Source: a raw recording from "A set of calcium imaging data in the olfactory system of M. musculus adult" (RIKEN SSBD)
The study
Two-photon GCaMP imaging in living adult mice of sensory neuron cell bodies, their axon terminals in glomeruli, and mitral/tufted cells, comparing activity during nasal airflow and during odors at several dilutions.

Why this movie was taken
It is one of many odor recordings. A tracheotomized mouse, under artificial sniffing (one cycle per 0.6 s, inferred), is given para-anisaldehyde 1:100 (dilution from the file name). GCaMP3 reports calcium in mitral/tufted cells (dendrites in glomeruli, inferred). Both panels show the same 509 x 509 µm field, 1.99 µm per pixel. Left: fluorescence, fixed contrast. Right: dF/F against the mean of 48-53 s; black no change, red to yellow to white increase, blue to cyan decrease. 88 frames, 0.429 s apart (3-frame running mean), cover 39.9-77.3 s of an 81 s recording. Stimulus times are not recorded; onset near 55 s is inferred from other trials, offset unknown. No motion or bleaching correction; single sniffs cannot be resolved, and fast flicker or banding may be aliasing.

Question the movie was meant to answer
Does the calcium signal change around the presumed odor period, and if so where, when and in which direction?

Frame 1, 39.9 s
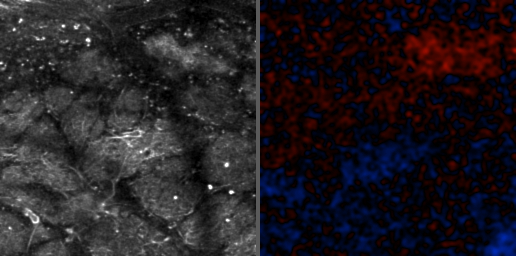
The dorsal olfactory bulb is being filmed at its glomerular layer, where each glomerulus gathers axons from sensory neurons that share one odorant receptor and passes their glutamate signal to the apical tufts of mitral and tufted cells. Those tufts carry GCaMP3, so they probably make up the rounded patches of textured neuropil here, separated by dark seams where the unlabelled periglomerular cells and vessels presumably lie. A few bright, thick processes running between patches look like dendrites; the compact bright spots could be autofluorescent debris or GCaMP-filled structures.

Normally, odor recruits a subset of glomeruli, while periglomerular and short-axon cells inhibit others. In other work, airflow alone also drives sensory neurons mechanically, so artificial sniffing may keep this circuit rhythmically active. The experiment asks what para-anisaldehyde adds to that.

About 15 s before the presumed odor, the circuit is in its ongoing state. The elongated, brightly resting glomerulus and its surroundings sit modestly above their later baseline, while the central and lower neuropil sits slightly below. This suggests calcium fluctuates without odor, perhaps with sniffing, but the broad upper-lower split could also come from sampling successive image lines at different sniff phases. No discrete glomerular odor pattern is present.

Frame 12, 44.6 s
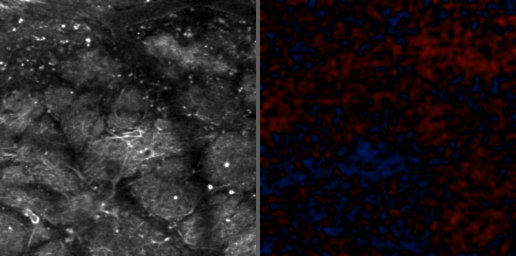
Mitral and tufted cell tufts keep fluctuating around their resting calcium level, with no sustained change. The elongated, brightly resting glomerulus and its surroundings sit slightly high at 39.9 s, weaken, and recover partially around 41.6, 42.9 and 44.6 s. The central neuropil tends to dip when they rise. This recurrence of about 1.5 s is what a 0.6 s sniff cycle would give when sampled every 0.429 s, so it strengthens the earlier suggestion that airflow-driven input rhythmically modulates these tufts. The opposed regions need not be truly antagonistic, because they are scanned at different sniff phases; brain movement with each sniff could also contribute.

One more local event stands out: a compact soma-like structure among the lower glomeruli, with a thin process leading away, brightens from 40.3 s, peaks near 20% at 40.8 s and is back at baseline by 42.0 s. It may be a spontaneous burst in one tufted cell, though a momentary focus shift remains possible.

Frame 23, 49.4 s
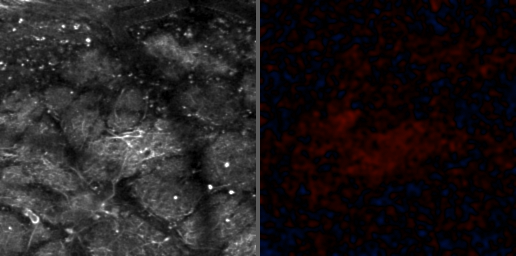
Mitral and tufted cell tufts still show only weak, reversible swings in calcium, about 5 s before the presumed odor. The central dendrite-rich neuropil is low around 44.4, 45.9, 47.4 and 48.9 s and recovers in between, most strongly at 46.3 s and at 49.4 s, when the glomerulus beside it rises too. Because 49.4 s lies within the baseline window and the same tissue was low just before, this rise is part of the ongoing fluctuation rather than an early odor response.

The dips keep the spacing of about 1.5 s noted earlier, although every second recovery is weaker. The match to an aliased 0.6 s sniff cycle therefore holds, and irregular network activity is less likely. The elongated glomerulus opposes the center at 45.9 s but rises with it at 46.3 and 49.4 s, which argues against fixed antagonism.

The soma-like structure that flashed at 40.8 s brightens again, peaking at 47.6 s and fading by 48.9 s. The return of activity in the same place favors recurrent spontaneous bursting of one cell.

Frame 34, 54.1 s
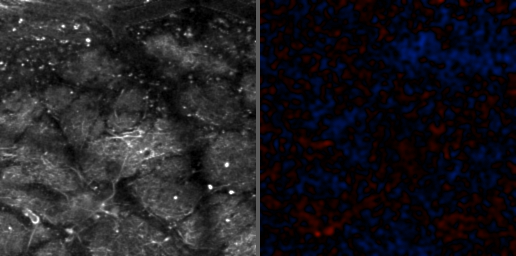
Mitral and tufted cell tufts are still in their ongoing, airflow-driven or spontaneous state just before the presumed odor, with no sustained calcium change. The central dendrite-rich neuropil loses its 49.4 s rise by 50.2 s, then is faintly raised at 51.1, low at 51.9, raised at 52.4 and low at 53.2 s. This swing of roughly 1.5 s again fits the aliased sniff rhythm.

The elongated glomerulus opposes the center at 51.1 and 51.9 s, but by 54.1 s it is low while the center is near baseline. That dip is the clearest here, yet it resembles the one at 51.1 s that reversed; only persistence would suggest inhibition by odor.

From about 53.2 s the soma-like structure that flashed at 40.8 and 47.6 s rises slowly again, and by 54.1 s a second compact spot and a thin process beside it are raised too. This may be another tufted cell burst, although slight brain movement could produce such thin streaks.

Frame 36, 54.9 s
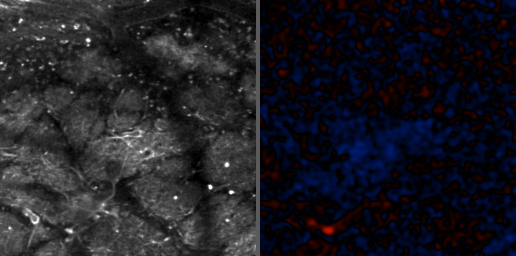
A probable tufted cell among the lower glomeruli is raising its calcium. The compact, soma-like structure already slightly bright at 54.1 s holds through 54.5 s and is stronger at 54.9 s, and the thin process leading from it toward the branching dendrite rises too. A shared rise in soma and process, with no obvious paired decrease alongside, favors spiking in one cell over brain movement. It could be another spontaneous burst like the one suspected at 40.8 s, or the start of odor drive: the running mean blends in a sample slightly after 54.9 s, close to the uncertain onset.

The glomerular tufts show no odor pattern. The elongated glomerulus stays low at 54.5 s but largely recovers by 54.9 s, which argues against sustained odor inhibition there. The central dendrite-rich neuropil dips instead, weakly at 54.5 s and more clearly at 54.9 s. This alternation resembles the ongoing, probably sniff-linked swing, so the new dip cannot yet be called inhibition.

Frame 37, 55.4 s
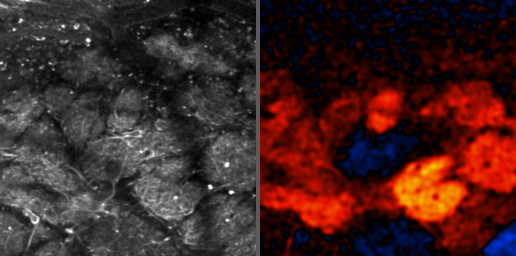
Mitral and tufted cells now respond to a strong, synchronous input, almost certainly para-anisaldehyde reaching the sensory neurons. Calcium rises in many glomerular tufts within one interval, far beyond the earlier swings. The notched lower glomerulus leads, followed by its lateral neighbour, the small ring-bounded glomerulus and several patches on the opposite side. Each rise fills a glomerulus and stops at its border, as expected when axons sharing one receptor release glutamate onto their own tufts; brain movement would not do this. Such broad recruitment suggests that 1:100 engages many receptors. If the running mean is centered, most of the rise occurred just after 55.4 s.

The central neuropil remains only as low as before, but the corner glomerulus and part of the lowest row newly dip, possibly through periglomerular or short-axon cell inhibition. The elongated glomerulus barely changes.

The soma-like burst at 54.1-54.9 s preceded this response, so it was probably spontaneous. The compact spot inside the leading glomerulus does not share its rise, favoring autofluorescence.

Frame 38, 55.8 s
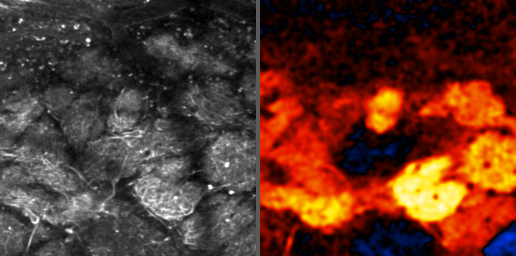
Sensory drive to the responding mitral and tufted cell tufts is still building, and calcium climbs in the glomeruli already recruited. The notched glomerulus stays strongest and the ring-bounded one, the lateral neighbour and the opposite patches keep roughly their rank, so each probably scales with how well its receptor binds the odor. The patch between the notched and corner glomeruli, only faint at 55.4 s, now clearly joins. Part of this ramp comes from the running mean and GCaMP3's slow kinetics, so true firing probably rose more abruptly.

The corner glomerulus and part of the lowest row remain low beside these rising neighbours, which modestly strengthens the case for lateral inhibition. The central dip shrinks instead, perhaps through weak excitation, the sniff-linked swing or out-of-focus light from active tissue. The elongated glomerulus still shows little response.

A thin process below the lower glomeruli also brightens, possibly a dendrite of a recruited tufted cell, though slight movement could mimic this.

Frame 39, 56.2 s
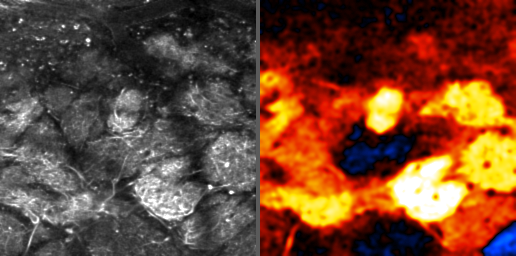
Sensory drive is still pushing up calcium in the mitral and tufted cell tufts, now across a broader set of glomeruli. Much of the notched glomerulus has exceeded the display range, so its further growth can no longer be judged well, and the ring-bounded one approaches that limit. The glomerulus between the lateral neighbour and the elongated one climbs fast enough to nearly match that neighbour. It filled to its border at 55.8 s but was weaker, so rank is less fixed than I suggested: its axons may be recruited more slowly, or line-scan timing may exaggerate the lag.

The brightest end of the elongated glomerulus now rises by about a quarter, a weak, late response.

The corner glomerulus falls further while its neighbours climb. Lateral inhibition would do this, but so would a loss of ongoing sensory drive: in other work, suppressed mitral and tufted calcium was nearly always matched by reduced glutamate input (PMC8059884). The lowest-row dip shrinks, weakening the case there. The central dip deepens again, so inhibition and the sniff-linked swing both remain possible.

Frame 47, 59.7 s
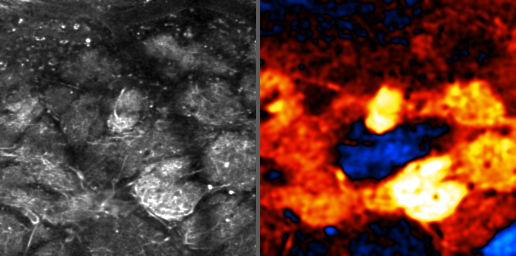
Mitral and tufted cell tufts pass their peak, and excitation weakens while suppression grows. Most recruited glomeruli are highest around 56.2-57.1 s. By 59.7 s the lateral neighbour, the late-joining glomerulus and the large lower patch opposite lose about 40%, while the ring-bounded glomerulus loses about 20%; off-scale display hides part of the notched glomerulus's decay. Such unequal fading suggests continuing odor with receptor adaptation or GABAergic feedback onto axon terminals, though falling odor concentration is possible. The elongated glomerulus responds only briefly: its bright end peaks with the others, then mostly fades.

The central neuropil no longer alternates: its dip deepens and spreads from 57.5 s up to the edge of the ring-bounded glomerulus. Sniff-linked swing is therefore unlikely as sole cause; sustained interneuron inhibition or reduced ongoing sensory drive could each explain it. The corner glomerulus stays strongly low, the lowest row only weakly. Tissue far from the responders stays close to baseline, so a general drift is too small to explain the central dip.

The soma-like structure that burst before the odor is switched off. Its calcium falls below baseline by 58.0 s and stays low, although neighbouring tissue is raised. In other work, odor likewise silences some spontaneously active neurons around glomeruli (PMC3578271).

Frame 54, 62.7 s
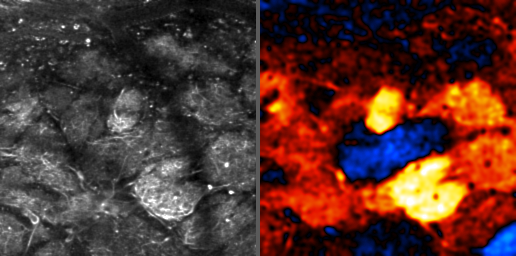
Sensory drive to the mitral and tufted cell tufts keeps weakening gradually, while suppression of the central neuropil deepens. The lateral neighbour and the patches opposite the notched glomerulus lose calcium most clearly, the ring-bounded glomerulus holds better, and more of the notched glomerulus returns within display range, showing that it too is declining. The slow, unequal fall, with no abrupt drop, fits receptor adaptation or presynaptic GABAergic feedback during continuing odor, although slow odor clearance could look similar.

The central neuropil sinks further and more uniformly, with a sharp edge beside active glomeruli. Falling below baseline implies that these tufts had ongoing, perhaps airflow-driven, calcium to lose. Interneurons may be inhibiting them, or the odor may be reducing the glutamate input that sustained them; calcium in the tufts alone cannot separate the two. Fading out-of-focus light from neighbours may also unmask more of the dip. The corner glomerulus stays low, and the lowest row dips only slightly.

The soma-like cell stays below baseline, though less deeply than at 59.7 s.

The elongated glomerulus's fainter end now slips slightly below baseline, but nearby unresponsive tissue shows similar small dips, so a focus or blood-volume change remains plausible there.

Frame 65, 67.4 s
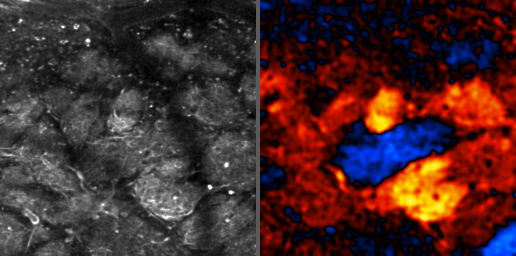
Excitatory drive to the mitral and tufted cell tufts mostly holds, with small fluctuations, until about 66.6-67.0 s, then falls quickly. By 67.4 s the large lower patch opposite the notched glomerulus and the lateral neighbour drop to about half their level at 66.6 s; the notched and ring-bounded glomeruli also fall but stay clearly active. Such a synchronous loss probably marks odor leaving the nose, which would place the earlier slow decline within continuing odor and favor adaptation or presynaptic inhibition over clearance. Repeat trials show the drop at the same time, as a valve closing on schedule would.

The glomerulus that joined late, between the lateral neighbour and the elongated one, now outlasts that neighbour, which supports genuinely slower input there.

The central neuropil, the corner glomerulus and the soma-like cell do not rebound with this fall, so their suppression may outlast excitation, although slow calcium recovery or a focus shift could contribute. The lowest-row dip weakens again. A thick process beside the central neuropil stays bright as its surroundings fade, perhaps a dendrite with slower calcium clearance, though slight displacement could mimic this.

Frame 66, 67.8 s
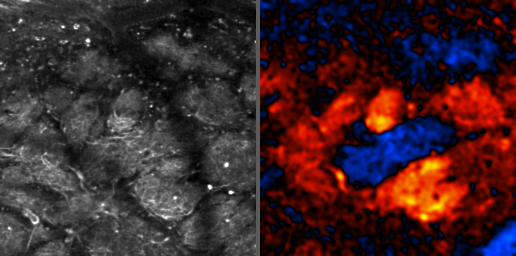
Mitral and tufted cell tufts keep losing calcium after the sharp drop, most clearly in the ring-bounded, notched and late-joining glomeruli. Persistence across another interval strengthens the case that odor has left the nose. The remaining signal, still well above baseline, probably combines GCaMP3's slow decay, the running mean and some lingering receptor activation. The ring-bounded glomerulus fades unevenly: its fiber-rich end stays highest, perhaps because thicker dendrites clear calcium more slowly. The patches opposite the notched glomerulus diverge: the outer and large lower ones keep falling, while the one level with the ring-bounded glomerulus holds.

The central neuropil's dip becomes slightly shallower at its core, the corner glomerulus eases a little, and the soma-like cell climbs back almost to baseline. This is compatible with suppression beginning to relax, although for the glomerular tissue the change is too small to call recovery.

The elongated glomerulus and the dim tissue around it sink further below baseline. Because this dip crosses glomerular borders and resembles pre-odor swings, sniff modulation or a focus or blood-volume change is likelier than new, glomerulus-specific inhibition.

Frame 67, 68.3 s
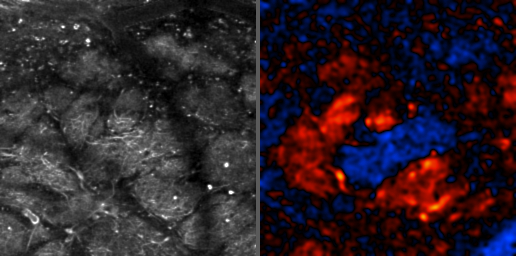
Mitral and tufted cell tufts lose most of their remaining odor-driven calcium. The ring-bounded glomerulus drops to near baseline except at its fiber-rich end, and the late-joining glomerulus and the lateral neighbour approach baseline. This continued fall makes odor offset the best explanation. The notched glomerulus dims more evenly, leaving streaks and spots near its rim, possibly thick dendrites that clear calcium slowly, though slight displacement would also show at such edges.

The patches opposite the notched glomerulus follow the same course at different speeds: the large lower and outer ones reach baseline, the middle one fades a little, and only the one level with the ring-bounded glomerulus keeps its level. Input that decays more slowly, or excitation sustained within that glomerulus, could hold it up.

The central neuropil's dip stays clear, and the corner glomerulus's, though shallower, does too, so their suppression is outlasting much of the excitation. The soma-like cell has already crossed above baseline, so its release is faster. The elongated glomerulus starts back toward baseline, supporting a reversible swing there rather than odor inhibition.

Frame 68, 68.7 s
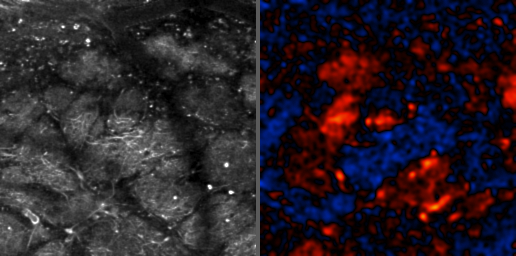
The mitral and tufted cell tufts keep returning toward rest after the presumed odor offset, and suppression is now relaxing too. The body of the ring-bounded glomerulus slips slightly below baseline while its fiber-rich end stays raised, and the notched glomerulus dims to spots and streaks mainly near its rim.

The patches opposite the notched glomerulus split: the large lower and outer ones slip just below baseline, the middle one fades to half, the one level with the ring-bounded glomerulus holds, and the glomerulus above that one brightens. That last rise begins as odor drive ends, so release from inhibition or returning airflow input is possible there.

The corner glomerulus loses most of its dip and the central neuropil becomes shallower, as expected if suppression fades more slowly than excitation, though one interval cannot exclude a fluctuation. The soma-like cell, silenced during odor, is now clearly above baseline, which looks like rebound firing. The thick process beside the center now has a dip along its flank, so slight displacement probably contributes to its persistence.

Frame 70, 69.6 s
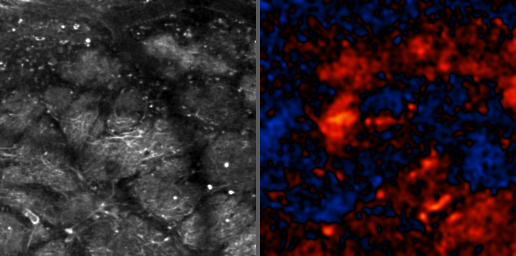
The circuit is coming out of suppression, and two groups of tufts now cross baseline in opposite directions. The central neuropil has lost its dip by 69.1 s and stays near baseline. The corner glomerulus, the most strongly suppressed during odor, crosses baseline and by 69.6 s stands about 9% above it, only modestly beyond its pre-odor swings. The patch between it and the notched glomerulus, weakly excited during odor, rises more, to about 15%. This prompt recovery makes slow drift unlikely as the main cause of the dips.

The clearest rebound is in the soma-like cell: silenced during odor, it peaks about a third above baseline at 69.1-69.6 s. Suppression followed by an offset burst fits release from inhibition, or renewed airflow drive; offset-responsive neurons are known around glomeruli (PMC3578271).

The lateral neighbour, strongly driven earlier, sinks below baseline, as the ring-bounded glomerulus's body already has. Receptor adaptation or lingering feedback inhibition could leave such an undershoot.

The elongated glomerulus and its surroundings also rise, crossing glomerular borders, so a sniff-linked swing may contribute. The patch level with the ring-bounded glomerulus strengthens, and the large lower patch stays slightly below baseline. The notched glomerulus's rim streaks hardly change while its body fades, so slow clearance or slight displacement could sustain them.

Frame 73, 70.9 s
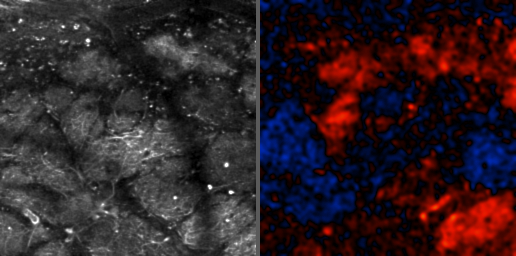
Mitral and tufted tufts are settling into a post-odor pattern that partly reverses the response. The patch between the corner and notched glomeruli climbs to about 24% by 70.9 s and fills out to its border. It was excited during odor and fell almost to baseline, so this is a second rise, perhaps a delayed off-response in its sensory axons or returning airflow input once inhibition lifts. The corner glomerulus itself, suppressed during odor, stays only about 10% above baseline, a modest rebound. The central neuropil hovers at or slightly below baseline, so release from suppression does not guarantee rebound. The soma-like cell's rebound decays through this interval, as a transient offset burst would.

The lateral neighbour stays below baseline, and a broad undershoot deepens in patches on the opposite side of the field by 70.4 s, then holds. Adapted sensory input or lingering feedback inhibition could explain this. The ring-bounded glomerulus's body stays slightly below baseline as its fiber-rich end fades, and the patch level with it weakens from its 69.1-69.6 s peak.

The elongated glomerulus and its surroundings stay raised after a slight peak at 70.0 s. That persistence weakens my sniff-swing explanation; returning airflow drive or a slow focus or blood-volume shift fits better.

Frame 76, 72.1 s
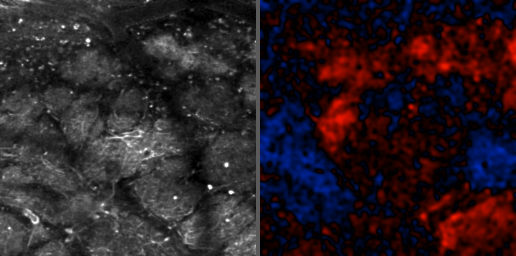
The post-odor rise in the patch between the corner and notched glomeruli has peaked, and its mitral and tufted cell tufts lose some calcium at each step from 70.9 to 72.1 s, though they stay well above baseline. A rise followed by slow decay suits a transient off-response or release from inhibition better than a lasting baseline shift. The corner glomerulus itself falls back to baseline at 71.7 s and rises again slightly, so its modest rebound is already over or lost in its ongoing swing. The soma-like cell's rebound has mostly decayed too.

The central neuropil has left odor suppression but is not steady: it sinks slightly at 71.3 and 71.7 s, then moves just above baseline at 72.1 s. The patch level with the ring-bounded glomerulus weakens and recovers alongside it, so the pre-odor-like, probably sniff-linked swing seems to have returned, although scan timing or movement could contribute.

The lateral neighbour and the patches across the field keep their undershoot through this swing, favoring adapted input or lingering inhibition. The ring-bounded glomerulus's body is now nearly at baseline. The notched glomerulus's rim streaks fade gradually, as slowly clearing calcium would and a fixed displacement would not.

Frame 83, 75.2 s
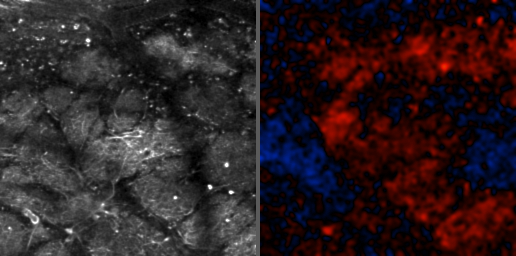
Mitral and tufted tufts are moving back toward rest, but one strong responder gains calcium again. The body of the notched glomerulus had faded nearly to baseline; from 72.6 s it rises again by a few percent, and by 74.3-74.7 s a weak signal fills much of it. Slow calcium clearance, which I kept open for its rim streaks, cannot explain a renewed rise. Returning airflow-driven input as adaptation or feedback inhibition lifts is more likely, though a focus shift is possible. The soma-like cell likewise becomes more active again from 73.4 s.

The undershoot is easing too: the lateral neighbour becomes shallower by 75.2 s and the patches across the field slightly so, as expected if adaptation or lingering inhibition wears off.

The central neuropil dips at 73.0 and 74.7 s and rises at 73.9 and, more clearly, 75.2 s. This is the same swing of about 1.5 s as before the odor, so airflow probably modulates these tufts again. The patch between the corner and notched glomeruli declines overall, with a partial recovery around 73.9-74.3 s, and the corner glomerulus only fluctuates near baseline, while the elongated glomerulus stays raised.

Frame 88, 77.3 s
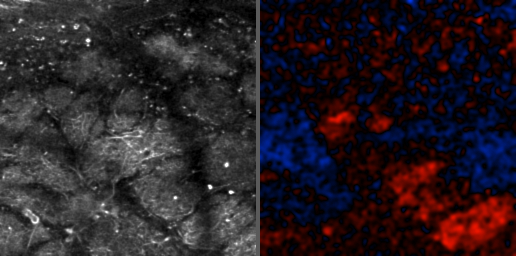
The bulb ends the movie with calcium still unevenly reset, and airflow-like swings lie over that pattern. The notched glomerulus's tufts strengthen slightly at 76.0 s and stay raised, supporting renewed input after adaptation or feedback inhibition lifts. The patch between the corner and notched glomeruli weakens to 76.4 s, then by 77.3 s exceeds its 75.2 s level, so my single decaying rise was too simple: a sniff-linked swing probably rides on a lasting elevation. The corner glomerulus itself stays within its pre-odor range. The soma-like cell remains moderately raised.

The undershoot persists in the lateral neighbour and across the field with little further change, so recovery from adaptation or lingering inhibition is incomplete. The central neuropil dips at 76.0 s, is slightly raised by 76.9 s, then dips along its upper part at 77.3 s, while the ring-bounded glomerulus's fiber-rich end regains signal. That band-like dip could reflect scan timing or brain movement.

The elongated glomerulus and its surroundings fall together toward baseline, most clearly by 77.3 s. This shared loss favors a reversible airflow, focus or blood-volume effect over a glomerulus-specific odor aftereffect.

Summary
Sensory neurons sharing an odorant receptor converge on one glomerulus and excite its mitral and tufted cell tufts, while local interneurons can suppress other glomeruli. From 39.9 to 54.9 s the tufts showed only small, reversible swings about 1.5 s apart, as an aliased sniff rhythm would give. At 55.4 s many glomeruli rose together, led by the notched one. Most peaked around 56.2-57.1 s and then faded slowly, probably through receptor adaptation or presynaptic inhibition. The corner glomerulus fell below baseline at once and the central neuropil from about 57.5 s. A soma-like, probably tufted cell that had burst spontaneously was also suppressed. Excitation dropped sharply by 67.4 s, probably at odor offset, and most suppression lifted by 69.1 s, when the soma-like cell rebounded. Afterward some strong responders undershot while other glomeruli rose, and the pattern was still uneven at 77.3 s.

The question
The movie clearly shows a calcium change at the presumed odor period, in both directions. Increases fill the notched, ring-bounded, late-joining and lateral-neighbour glomeruli and the patches opposite; they begin at 55.4 s, persist at 62.7 s and have largely ended by 68.7 s. Decreases reach about 30% in the corner glomerulus and 20% in the central neuropil and last until about 68.7 s. The corner is also low at 39.9 s, but only for an instant. The lowest row dips only weakly, and the elongated glomerulus responds weakly and briefly. Two repeat trials of the same field show the same map, onset and drop, so the response is tied to the trial schedule. The cause is only partly answered: stimulus times are unrecorded, no odor-free control was compared, and calcium in tufts cannot tell inhibition from lost input.

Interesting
1. An offset cell. The soma-like cell flashes at 40.8 and 47.6 s and again from about 53 s, falls about 17% below baseline during odor, and rebounds to about a third above it at 69.1-69.6 s. The suppression and rebound recur in the repeats, while the pre-odor burst times do not. Neurons inhibited by odor or excited at its offset are known around glomeruli (PMC3578271). Confidence in the event is high, in the cell type low. Trace its dendrite in a depth stack and record its spikes.

2. Sharply bounded suppression. The central dip deepens while neighbouring excitation fades, and ends soon after the presumed offset. Interneuron inhibition or loss of airflow-driven input could cause it; in other work, suppressed mitral and tufted calcium usually accompanied reduced glutamate input (PMC8059884). The dip is reliable, its cause open. Image glutamate or sensory terminals in the same glomeruli, block GABA receptors locally, and stop the sniffing.

3. Unequal aftereffects. The patch beside the corner, excited by about 40% early in the odor, falls almost to baseline and rises again to about 24% at 70.9 s. The glomerulus level with the ring-bounded one, also excited early, gains again at 69.1 s. The lateral neighbour undershoots from 69.6 to 77.3 s, and the notched glomerulus regains a few percent from 72.6 s. The suppressed corner itself rebounds by only about 10%. The repeats show the same overall pattern, so random drift is an unlikely source. Sensory off-responses, adaptation or release from inhibition may differ between glomeruli. Vary odor duration and compare terminals with tufts.

